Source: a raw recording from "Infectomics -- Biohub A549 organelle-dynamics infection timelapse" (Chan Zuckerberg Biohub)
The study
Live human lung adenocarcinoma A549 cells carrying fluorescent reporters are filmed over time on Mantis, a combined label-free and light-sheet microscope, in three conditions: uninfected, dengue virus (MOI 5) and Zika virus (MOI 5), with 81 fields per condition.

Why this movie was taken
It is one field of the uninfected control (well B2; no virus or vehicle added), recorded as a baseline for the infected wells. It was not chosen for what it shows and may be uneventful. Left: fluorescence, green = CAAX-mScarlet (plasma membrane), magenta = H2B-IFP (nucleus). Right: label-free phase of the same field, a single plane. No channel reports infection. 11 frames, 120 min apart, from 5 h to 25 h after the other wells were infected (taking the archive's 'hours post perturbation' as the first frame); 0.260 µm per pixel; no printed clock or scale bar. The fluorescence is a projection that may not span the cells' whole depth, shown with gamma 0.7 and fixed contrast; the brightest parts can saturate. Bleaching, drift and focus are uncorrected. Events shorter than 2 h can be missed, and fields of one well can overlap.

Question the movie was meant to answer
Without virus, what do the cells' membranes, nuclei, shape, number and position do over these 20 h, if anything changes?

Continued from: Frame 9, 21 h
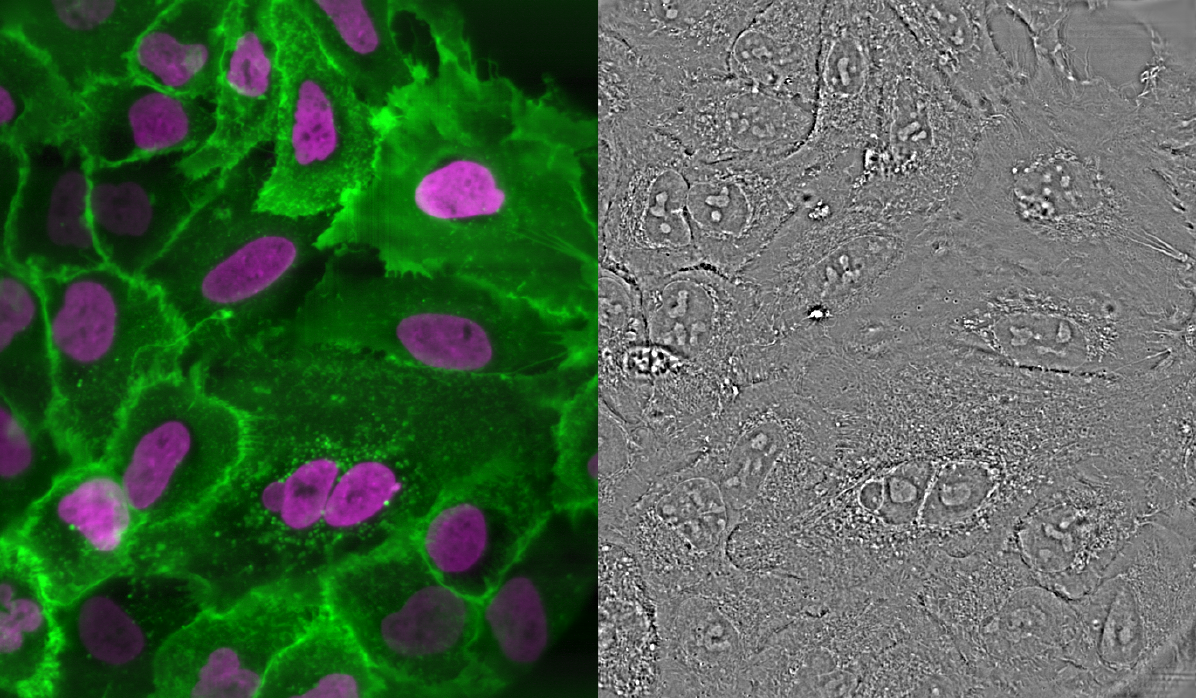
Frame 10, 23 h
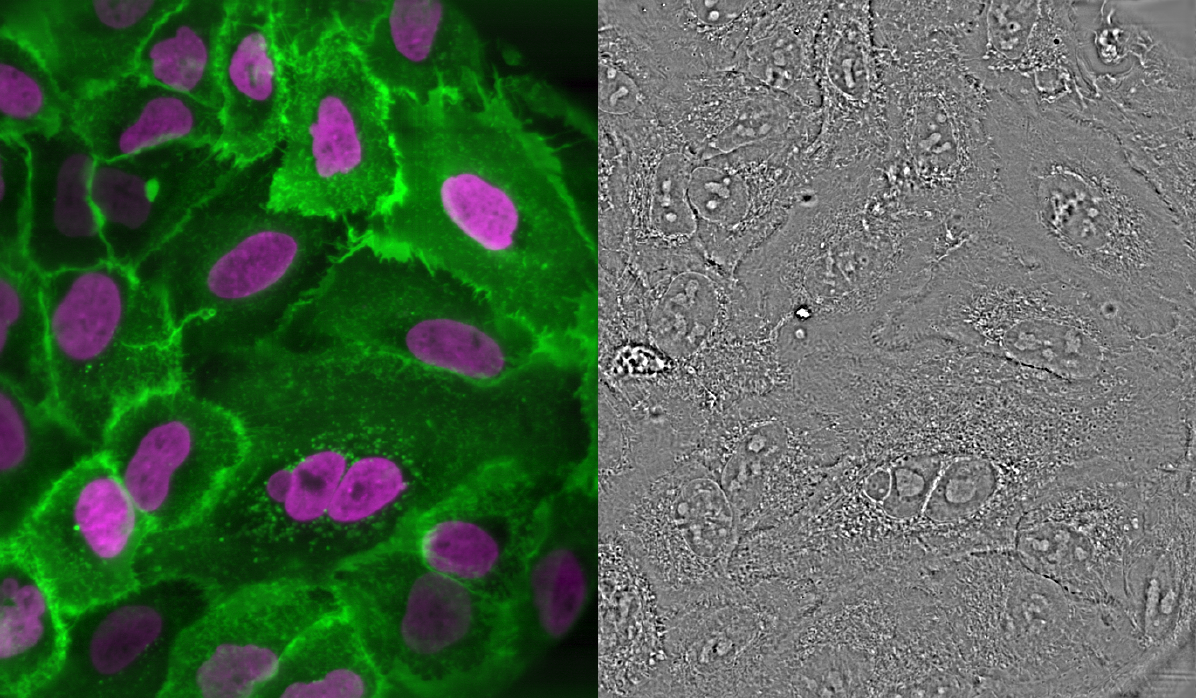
The bright-H2B cell has pulled back part of its broad front, so this layer keeps trading ground rather than steadily filling in. Its upper margin has withdrawn from the open space, leaving spiky CAAX strands, probably retraction fibres, while its nucleus moved about 7 µm toward the lower right. A nucleus at the top, probably the one beside the vacated area at 21 h, has moved roughly 16 µm toward it, as if its cell is taking up the space.

The jagged lobe has also retracted, yet the small gap beneath it has mostly closed: the neighbour below now meets it along a filopodia-rich edge. At the upper right, the stretched strands have given way to a refractile body with faint CAAX and no visible H2B, perhaps a collapsed fragment.

The putative upper-left daughters remain separate, and nucleoli now seem visible in both, consistent with completed division. The bright lower-left nucleus has smoothed again, further supporting reversible deformation. The giant cell hardly moved.

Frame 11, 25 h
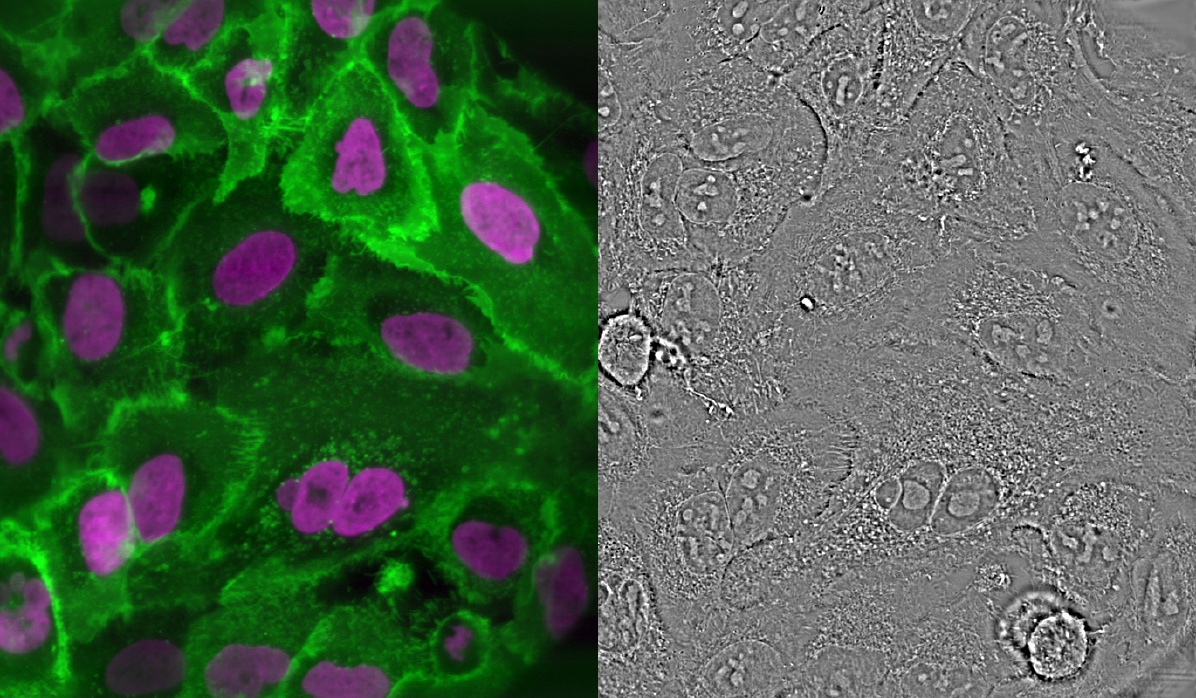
Two cells have newly rounded up, and both are probably in mitosis. Below and right of the giant cell, a spread cell with a full, dim nucleus has become a CAAX-ringed, refractile sphere about 14 µm wide. Its H2B is now a compact, irregular patch of about 9 by 5 µm, roughly twice as bright as that nucleus was at 23 h, as expected for chromosomes condensed in prometaphase or metaphase. CAAX-positive spikes, a membrane clump and small bare patches mark where its margin pulled in. In other cells, CDK1 dismantles focal adhesions at mitotic entry, so margins retract along fibres and the body rounds [PMC9106588]. Apoptosis would also shrink the cell and compact its chromatin, and phase shows a second, blurred body beside it, but the CAAX ring is intact and its H2B is one central mass.

A similar rounded cell at the left edge carries a bent H2B bar of about 11 by 4 µm, like a metaphase plate seen side-on; the granules beside it were already there at 23 h. Neither cell is followed further, so neither outcome is known.

On the right, the cell at the top moved its nucleus about 9 µm into the vacated space, and its CAAX-rich front now meets the bright-H2B cell's border. The giant cell hardly moved. Over 20 h, crawling and reversible reshaping dominate this baseline, with several probable divisions.

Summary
Uninfected A549 cells form a spreading epithelial layer: protrusions advance at free edges, cells adhere where they meet, and trailing edges pull off along retraction fibres. At 5 h the layer was loose, with bare substrate. A gap above the giant cell opened by 7 h and was sealed by 15 h, while the gap to its right had mostly closed by 13–15 h. Closure was reversible: on the right, cells traded ground, and edges withdrew at 21–23 h.

The cells probably divided several times. The best case, at upper left, had speckled H2B at 19 h and two matched nuclei at 21 h; two putative daughter pairs appeared by 9 h. At 25 h two rounded cells held compact, plate-like H2B, most likely mitosis. Segregation itself was never caught. One division may have failed: an edge cell with a smooth nucleus pulled back at 11 h and held a cluster of H2B lobes from 13 h to the end. Some nuclei deformed and recovered. The blebbed cell at 7 h and a rounded granular neighbour probably survived and respread, so no death is established. The giant multinucleate cell stayed spread throughout.

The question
The movie answers this partly. Membranes continually formed and withdrew ruffles, lamellae and filopodia (11, 15, 21 h). Most nuclei remained smooth or changed shape reversibly, and their positions shifted by up to about 29 µm between frames. Nucleated cells rose from roughly 20 to 25, including cells cut by the edge, so division cannot be fully separated from immigration. Layer coverage dipped at 7 h, rose to 13–15 h, then fluctuated slightly. Reversible rounding (7–11 h) and probable mitotic rounding (25 h) show that rounding alone would not identify viral damage; the H2B pattern must be read too. Two-hour sampling, field edges and limited depth leave divisions and deaths uncertain. One field cannot set normal rates or show any virus effect.

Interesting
1. The giant cell kept two nuclei and an attached smaller nuclear body for 20 h, and each large nucleus has one prominent, round nucleolus where most neighbours have several. This could reflect polyploidy with nucleolar fusion or altered rRNA synthesis. Multinucleation is fairly certain; its cause is not. DNA content, fibrillarin staining, EdU and longer lineage tracking would test this.

2. An indented nucleus at 11 h became dumbbell-shaped by 13 h, bean-shaped at 15 h and smoother by 21–25 h. Crowding or cytoskeletal tension probably deformed it. I am moderately confident it is one nucleus. Faster volumetric imaging with lamin and actin markers, plus myosin inhibition, could distinguish these forces.

3. The dim-H2B pair stayed adjacent from 9 to 25 h, with similarly low signal; at 9 h the two matched within a few percent and together equalled the single nucleus at 7 h. Sisters may inherit reporter expression and remain in contact, though their origin was not captured. Denser lineage imaging could test this and compare H2B similarity in sisters and unrelated neighbours.

